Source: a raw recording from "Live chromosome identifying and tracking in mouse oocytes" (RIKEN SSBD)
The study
The authors film single live mouse oocytes (B6D2F1/J) in 3D for about 10 h of meiosis I and follow individual chromosomes, asking how their size and position on the spindle relate to segregation errors.

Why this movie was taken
It is one of nine control-IgG oocytes provided from an experiment using Trim-Away (antibody-directed degradation) against the cohesin subunit Rec8; this oocyte received control IgG, and Rec8-depleted oocytes are not included. Mouse age, IgG dose and treatment time are unknown. Left: maximum projection of 17 confocal planes 1.5 µm apart, H2B-SNAP (chromosomes) magenta, tdTomato-CENP-C (kinetochores) green, overlap whitish; channel identities are inferred from appearance. Right: transmitted light, middle plane, same field. Each panel is 30.4 µm wide, only part of the oocyte. 210 frames, 3 min apart according to the archive, 0 to 627 min; time 0 is the start of recording. The stack seems registered (shifting black edges) and the field appears to follow the chromosomes, so their travel through the cell is not shown directly. The spindle is unlabelled and may lie at any angle. Contrast is fixed, without bleach correction.

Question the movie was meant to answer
How do chromosomes and their kinetochores move, arrange and segregate during meiosis I in a control oocyte, and when?

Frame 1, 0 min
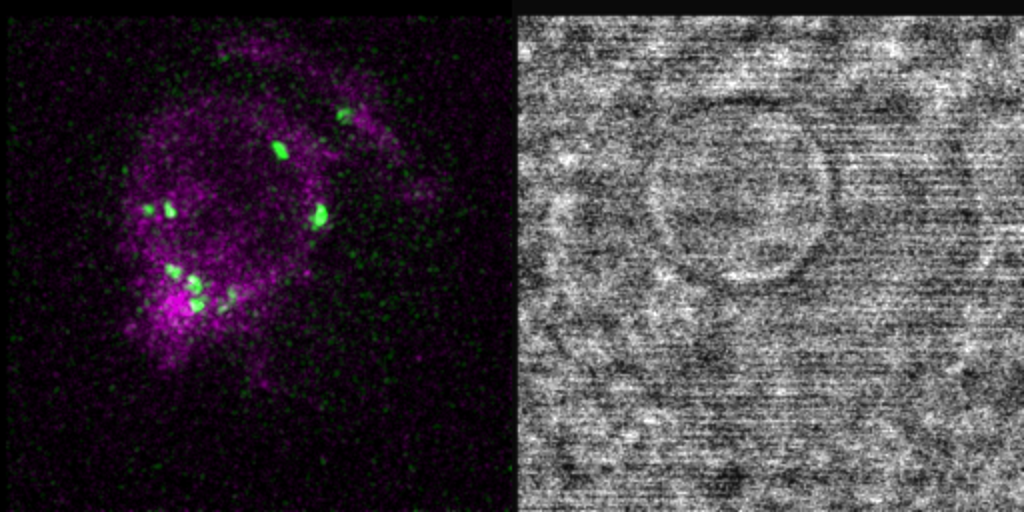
A fully grown mouse oocyte carries 20 bivalents, each a pair of homologous chromosomes linked by crossovers and by Rec8 cohesin along the sister arms. In meiosis I the nuclear envelope breaks down, a spindle assembles without centrioles, and kinetochores capture microtubules and orient the bivalents. Separase then cleaves arm Rec8, so homologs part while protected centromeric cohesin keeps sisters together. Half the chromosomes normally leave in a small polar body. This oocyte received control IgG, so its Rec8 should be intact, and it serves as the reference for how chromosomes move and segregate when cohesion is undisturbed.

The oocyte is still in prophase I arrest, or only just leaving it. The smooth sphere in transmitted light, about 11 µm across, is most likely the nucleolus, because H2B-marked chromatin wraps its rim; fainter curved edges farther out probably mark the nuclear envelope, roughly 25 µm across. The chromatin is diffuse, with one dense mass beside the nucleolus and a strand probably lying along the envelope. CENP-C forms only about nine or ten foci, mostly around the nucleolus, far fewer than 20 bivalents would give if separate, so centromeres are probably clustered in shared chromocentres. No individual bivalents can be distinguished yet.

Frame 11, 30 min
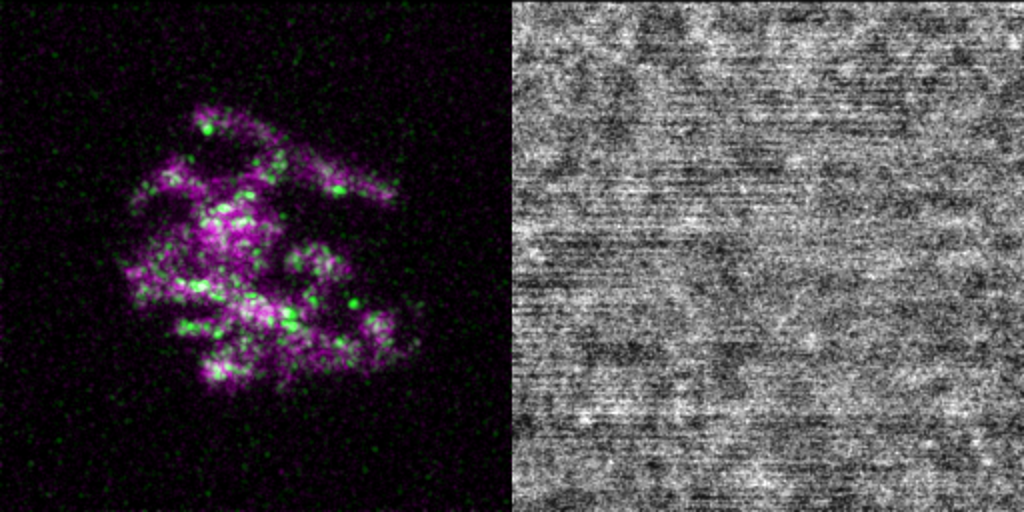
Between 9 and 15 min the oocyte leaves prophase arrest and its nucleus breaks down in two steps. The CENP-C haze that filled the nucleoplasm holds steady until 9 min and is almost gone by 12 min, as expected when free protein escapes through a ruptured envelope. The nucleolus outlasts it: still outlined at 12 min, it is gone by 15 min, and the H2B ring around it has collapsed into a dense mass, so this is not merely a focus shift. Rising CDK1 activity is the known trigger for both events.

Chromosomes then condense: by 21 to 30 min chromatin resolves into thick strands and clumps, although most bivalents still overlap. Centromere clusters began loosening earlier, when one focus on the nucleolar rim stretched and split by 9 min. Many more CENP-C foci are now visible, but weak speckle also covers the arms. Bleed-through alone explains this poorly, since dense chromatin at 15 min lacked it; excess CENP-C probably binds chromatin, so not every speck is a kinetochore. No spindle-like alignment is evident yet.

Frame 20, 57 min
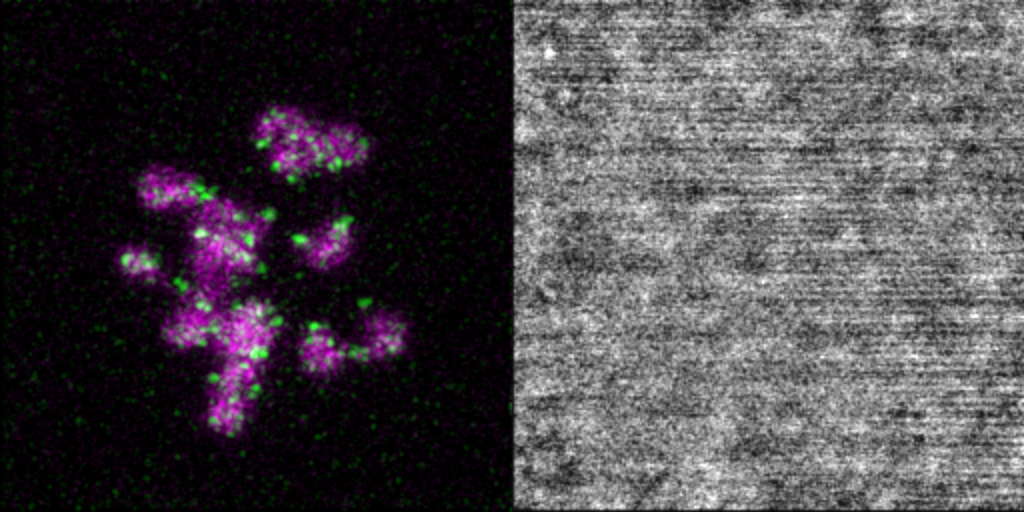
The bivalents are still condensing and are separating from one another, the usual lead-in to spindle attachment. The strand about 12 µm long at the edge of the group breaks into short bodies by 39 min, which draw together into a two-lobed clump about 7 µm long by 48 min. Gaps open in the central mass, and a small body is clear of it by 54 min. The group itself does not contract, so chromosomes are compacting locally rather than being gathered into a plate. Fewer than 20 bodies can be resolved, so several clumps must hold more than one bivalent.

CENP-C foci now stand out at chromatin edges. One isolated body, probably a bivalent, carries two from 48 min, as homologous centromeres might; a focus beside another sits just off the H2B signal from 36 min. Mouse centromeres lie at chromosome ends, and early microtubule pulling could extend them, but without labelled microtubules this is a guess. Many foci seem to face inward, which would fit a central microtubule mass. No stable alignment axis is evident.

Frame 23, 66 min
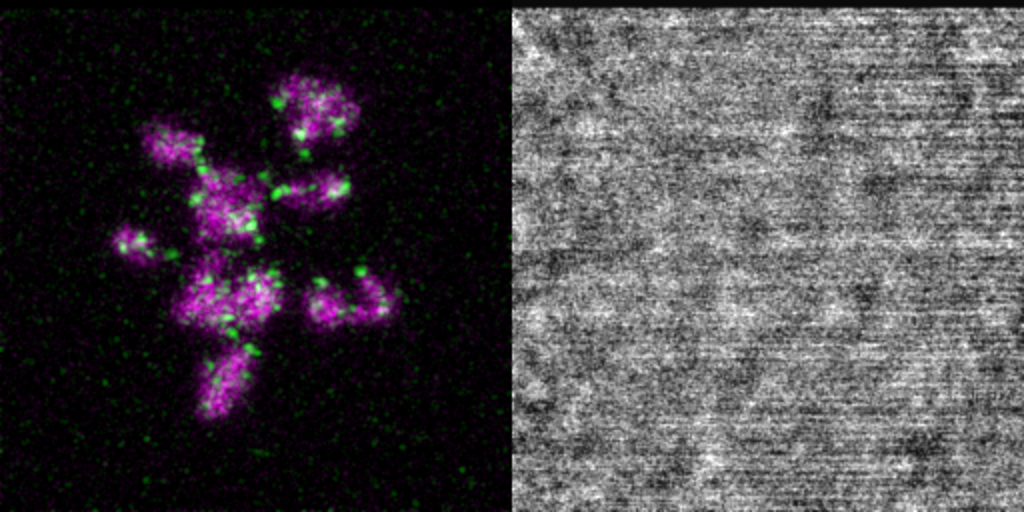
The bivalents are still separating, and their centromeres increasingly look as if they are being pulled. The elongated body below the central mass becomes separate by 63 to 66 min, with CENP-C foci on the end facing the group, and the central mass narrows towards two clusters. The upper two-lobed clump rounds up to about 5 µm, by either compaction or rotation.

The clearest sign of tension is one isolated body, probably a bivalent: its end foci lie 2 to 3 µm apart until 63 min, then almost 4 µm apart at 66 min, with thin chromatin between them. Tilting into the image plane could contribute. The small outlying body likewise keeps a focus on its inward side, at times joined by a faint chromatin tail.

These inward-leading foci strengthen the idea of a central microtubule mass; in other mouse oocytes, chromosomes first collect around such a mass. Here the group still spans about 20 µm, without a plate, so any attachments are probably early and unstable.

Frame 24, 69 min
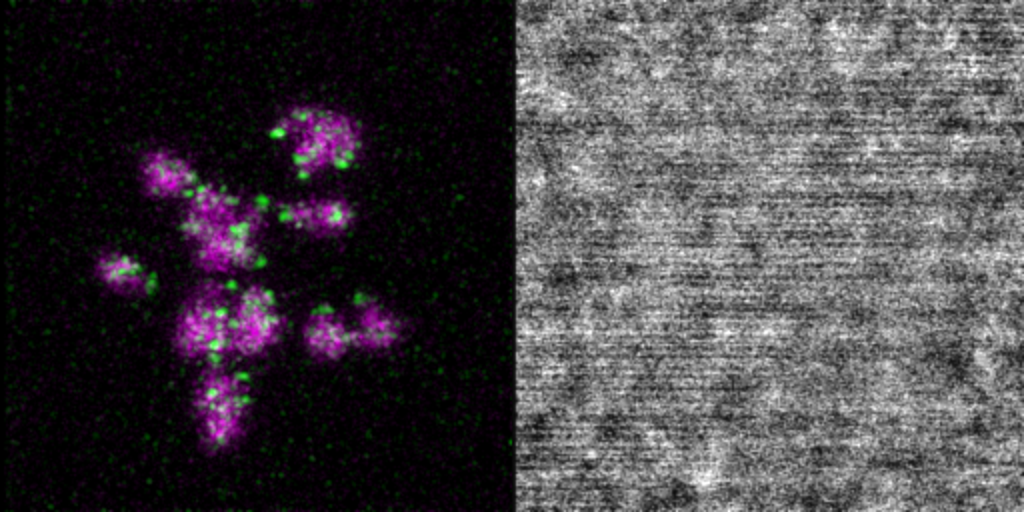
The bivalents keep their arrangement, but the pull inferred at 66 min did not last. The end foci of the isolated, probable bivalent come back from about 4 to 3 µm apart, within their earlier range, and its chromatin shortens with them. One centromere may have lost a microtubule attachment and let elastic chromatin recoil, or the body may simply have tilted. I therefore overstated this single stretch as the clearest sign of tension; at most it fits a brief, unstable attachment.

The two central clusters look more separate, as the faint chromatin between them thins and a CENP-C focus lies in the gap. The upper clump opens into a curved, C-like outline with several foci along its open side, which suggests several bivalents sharing an orientation. The outlying body keeps its inward focus, now slightly closer. These persistent orientations still favour early microtubule interactions, but no plate or common axis is forming yet.

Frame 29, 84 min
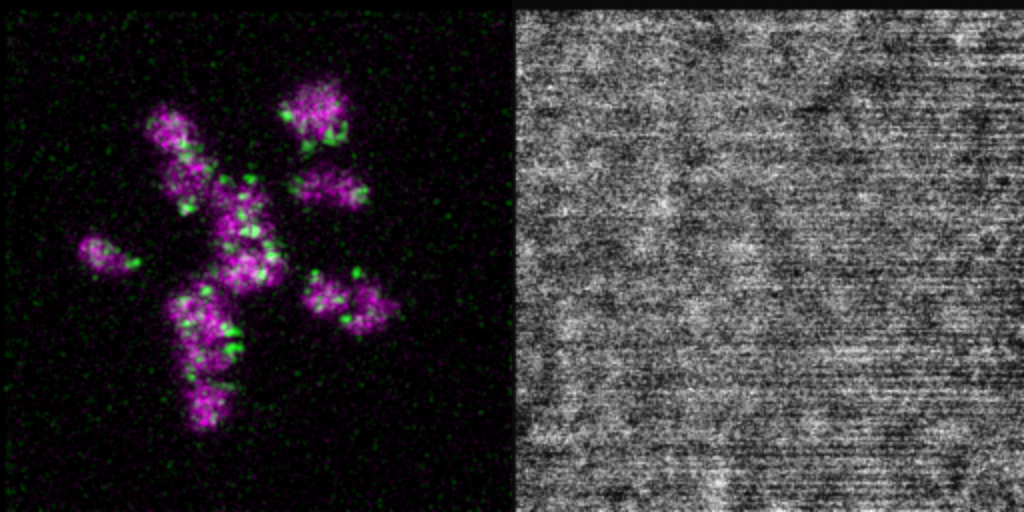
The bivalents are changing neighbours rather than travelling as fixed clumps, which is evidence that they move individually during early prometaphase. One lobe of the lower central cluster bridges towards the upper cluster by 72 to 75 min, then separates from its former partner and joins the upper group by 84 min. Meanwhile the upper cluster divides, and part of it stays beside the upper outlying body. So the separation of the two central clusters that I described at 69 min did not last; the gap closed and reopened between different chromosomes.

CENP-C foci keep facing inward on the upper clump and the outlying body, and several now line the inner edge of the lower cluster. This fits kinetochores interacting with a shared central microtubule mass, perhaps while chromosomes slide over its surface, though overlap in depth could mimic some exchanges. The isolated bivalent's foci fluctuate between about 3 and 4 µm, so stable biorientation is not shown. The group still spans about 20 µm, without a plate.

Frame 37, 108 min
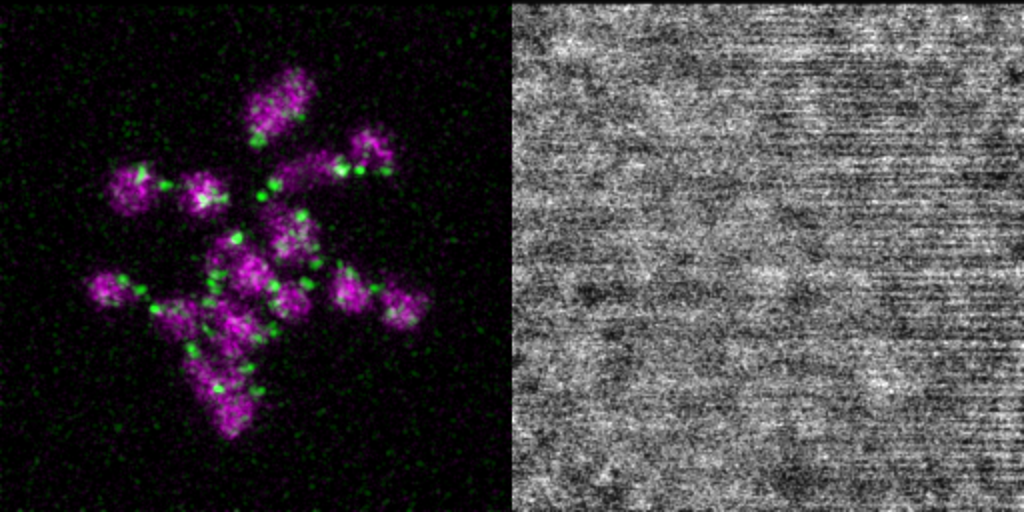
The bivalents are becoming individual bodies, and their kinetochores are increasingly drawn clear of the chromatin. About 15 or 16 bodies can now be told apart, approaching the expected 20. The upper clump sheds a body between 99 and 105 min. The left-hand pair overlaps into one mass by 93 min, then separates by 105 min with a CENP-C focus between the halves. A body leaving the central cluster at 87 min regroups with those beside it and stands apart again at 108 min. Continued compaction, with bivalents sliding past one another, probably explains this.

Many CENP-C foci now lie just beyond the H2B edge, which favours microtubule pulling on terminal centromeres. The isolated bivalent is thinner, its end foci roughly 4.5 µm apart, but tilt and neighbouring foci make lasting tension uncertain. Foci between neighbouring bodies do not all point inward, so a single central microtubule mass now looks too simple. The group still spans over 20 µm, without a plate.

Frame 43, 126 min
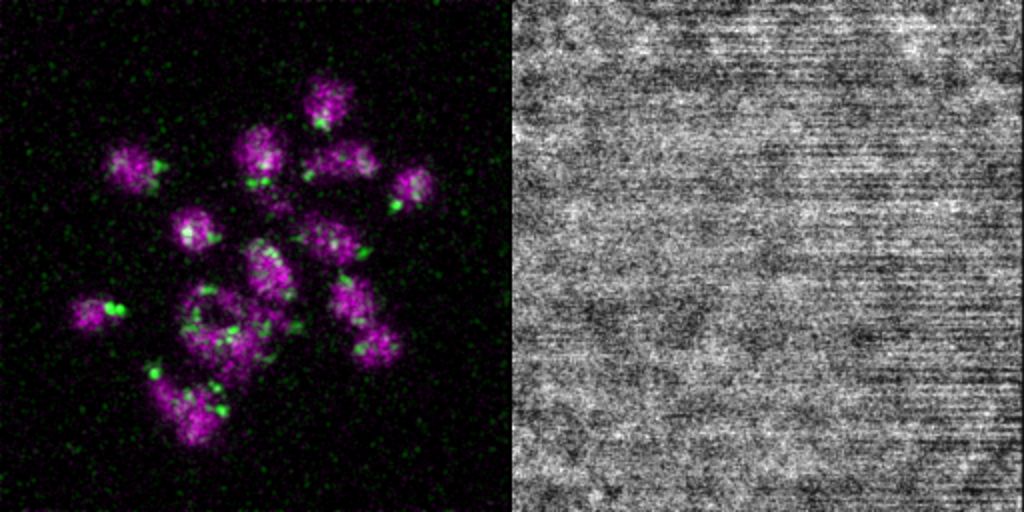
The bivalents are dispersing further, as early prometaphase in this oocyte continues almost two hours after nuclear breakdown. The upper clump narrows, then divides between 117 and 126 min, and each half carries CENP-C foci on its lower, inward side. The lowest bodies detach from the central mass by about 123 min, and one of its upper members stands clear by 126 min. The right-hand pair touches and then parts again, so not every contact lasts. The group still spans about 22 µm, with no plate.

The outer bivalents now look alike: their visible foci, often two side by side, sit on the inward face rather than at opposite ends. This suits centromeres drawn towards an inner microtubule mass before homologs face opposite poles, although the microtubules are unseen. With neighbours apart, several foci I found ambiguous at 108 min prove to face inward, so I discounted a central mass too readily. The thin bivalent shortens again, to under 4 µm between end foci, so sustained tension remains unproven.

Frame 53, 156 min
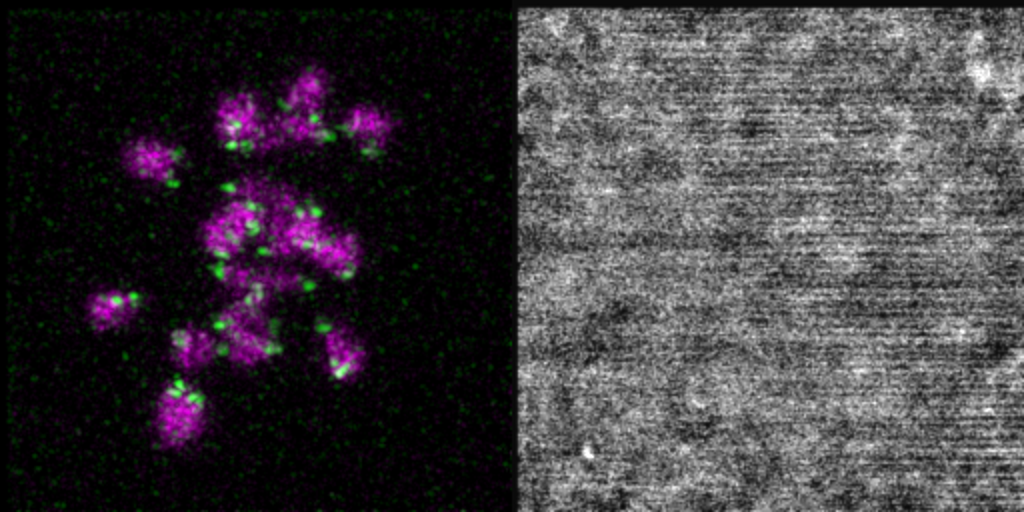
At least one bivalent now seems to hold sustained tension between its homologous centromeres. As the ring-like lower central mass opens by 132 min, a thin body emerges with CENP-C foci at both ends. They stay about 5.5 to 6 µm apart through 156 min, unlike the brief stretches seen before. Pulling towards opposite spindle poles, resisted by crossovers and arm cohesin, is the likely cause. A second faint, drawn-out body above it becomes clear by 141 min and lies roughly parallel, hinting at a shared spindle axis, though two bodies are weak evidence.

Other bivalents still exchange partners: one of the right-hand pair joins the central group by 132 min, and the left inner body has joined a smaller one by 141 min. Most outer bivalents keep their foci inward, so attachment is probably uneven. The group narrows from about 22 to 18 µm along the stretched bodies' direction but not across it. This could be an early step towards alignment, but there is no plate yet.

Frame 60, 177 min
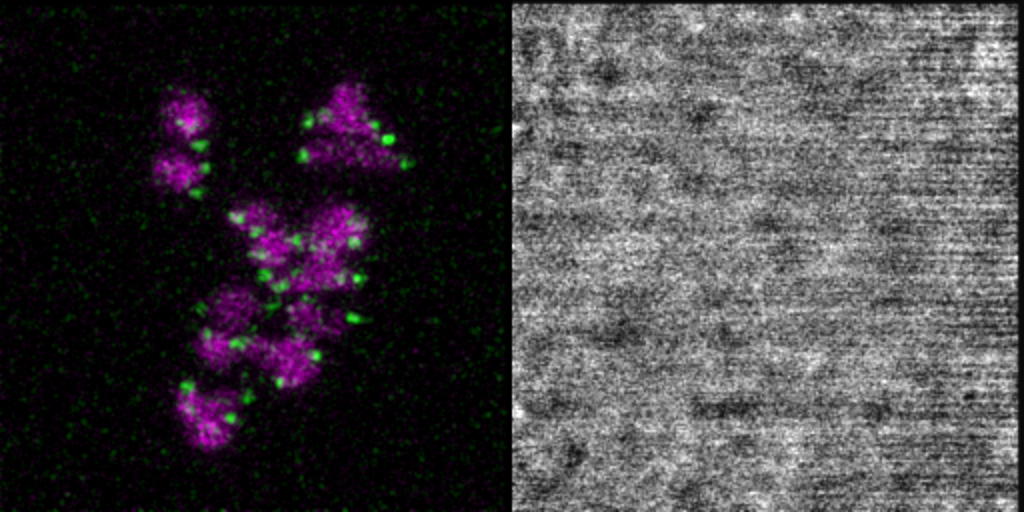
More bivalents now seem pulled towards opposite poles, and the group is beginning to align. Above the central mass, the faint drawn-out body shows CENP-C foci at both ends from 162 min. They stay roughly 6 µm apart through 177 min, while the body or overlapping pair beside it acquires opposed foci about 5 µm apart and nearly parallel. This strengthens the shared spindle axis I guessed at 156 min. The lower stretched body disappears into overlap after about 162 min, so its tension cannot be followed further.

The left inner and right outlying bivalents join the lower mass by about 171 min, narrowing the group from 18 to 15 µm along that axis while it remains about 22 µm across. Kinetochore pulling or sliding along microtubules could centre them this way. Alignment lags for two upper bivalents, which draw together off to one side with foci still facing the group, so they are probably not bioriented. The lowest body splits and rejoins, either two bivalents or one stretching. No plate has formed.

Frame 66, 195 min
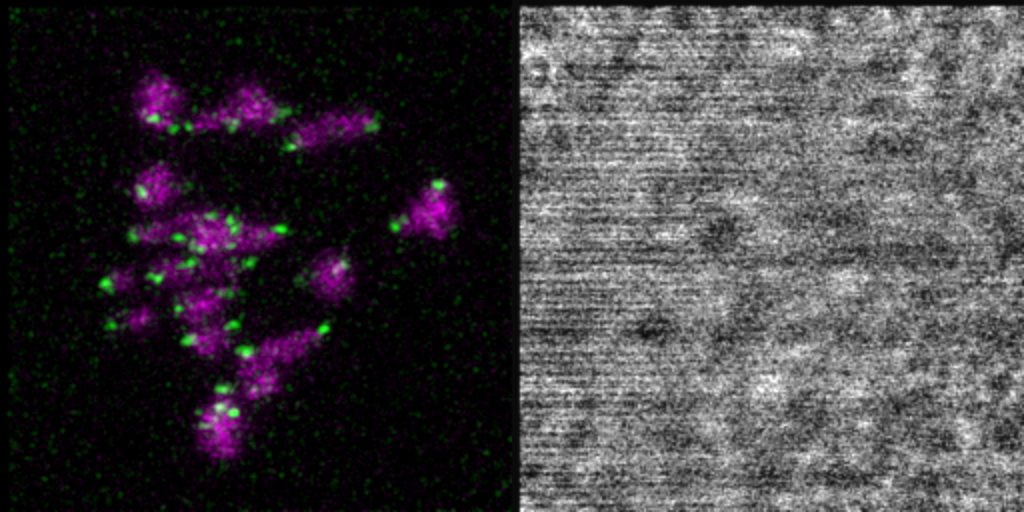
More bivalents are coming under two-sided pull about three hours after nuclear breakdown, yet they are spreading along the spindle axis rather than lining up. The central mass loosens from 180 min into roughly parallel, drawn-out bodies, several with CENP-C foci at opposite ends. The lower one holds its end foci about 5 µm apart from 186 min, and the upper pair separates into two stretched bodies. This strengthens the shared axis and suggests that biorientation is spreading, although overlap hides some focus partners.

The narrowing I described at 177 min did not last: the group widens from 15 to about 21 µm along this axis. Two compact bivalents leave the central mass by 183 min and part; one moves farther out while the other stays closer. One-sided attachments, or a lengthening bipolar spindle, could explain this. Rotation into the image plane fits less well, because the upper stretched body does not lengthen. The two left-hand bivalents separate from each other but remain compact, so they probably still lack stable biorientation. No plate has formed.

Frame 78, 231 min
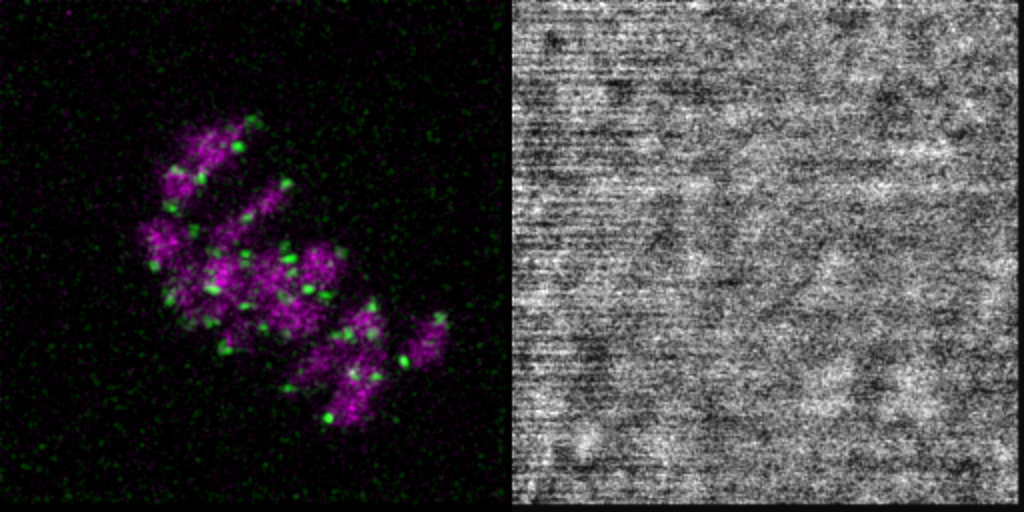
The bivalents are now congressing, and a loose plate is forming about 3.5 hours after nuclear breakdown. The group is widest along the spindle axis at about 207 min, roughly 24 µm, when one compact left-hand bivalent strays outward with its CENP-C foci facing the group. It rejoins by 219 min, and the right-hand outer bivalents also draw closer. By 231 min the group is an oblique band about 10 to 12 µm thick and 20 µm long, lying across the direction of the stretched bivalents. Kinetochore pulling and motors acting on the arms probably both contribute.

Biorientation appears to be spreading too: the lowest bodies, whose foci had faced inward, now include one with foci at opposite ends. The far-right bivalent already had opposed foci while outside the group, which weakens my 195 min guess of one-sided attachment for it.

The common axis also turns by about 25 to 30°, so the spindle, or the whole oocyte, is probably rotating.

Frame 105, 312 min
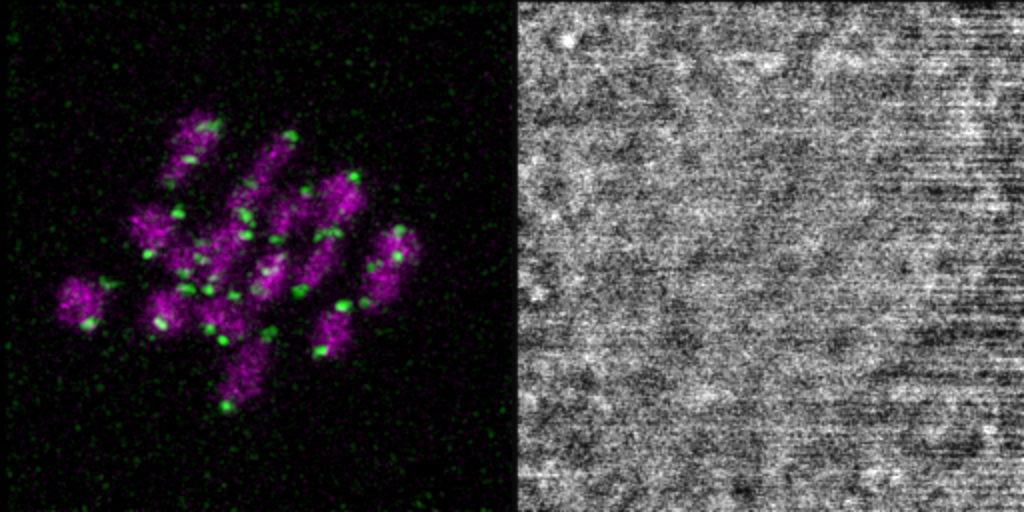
Almost five hours after nuclear breakdown, most visible bivalents are probably bioriented. By 258 min the crowded mass has opened into roughly 17 resolvable bodies, mostly parallel and many with CENP-C foci at opposite ends. That orientation persists through 312 min, so most of these bivalents are probably held from both poles, with crossovers and arm cohesin resisting the pull. Homologs have not parted.

The band I called a loose plate at 231 min did not last in this view: the group widens along the spindle axis from 10–12 to about 18 µm by 258 min, then narrows slightly, to 16–17 µm. Either bivalents scattered along the spindle again, or the plate tilted and is now seen partly face-on. Tilting fits end foci often only 3–5 µm apart, but the stack's depth is lost here.

Stragglers behave differently: the upper compact body rejoins by 285 min, and the upper-right one draws in by 312 min. The left one stays outside, compact, so its attachment may still be incorrect.

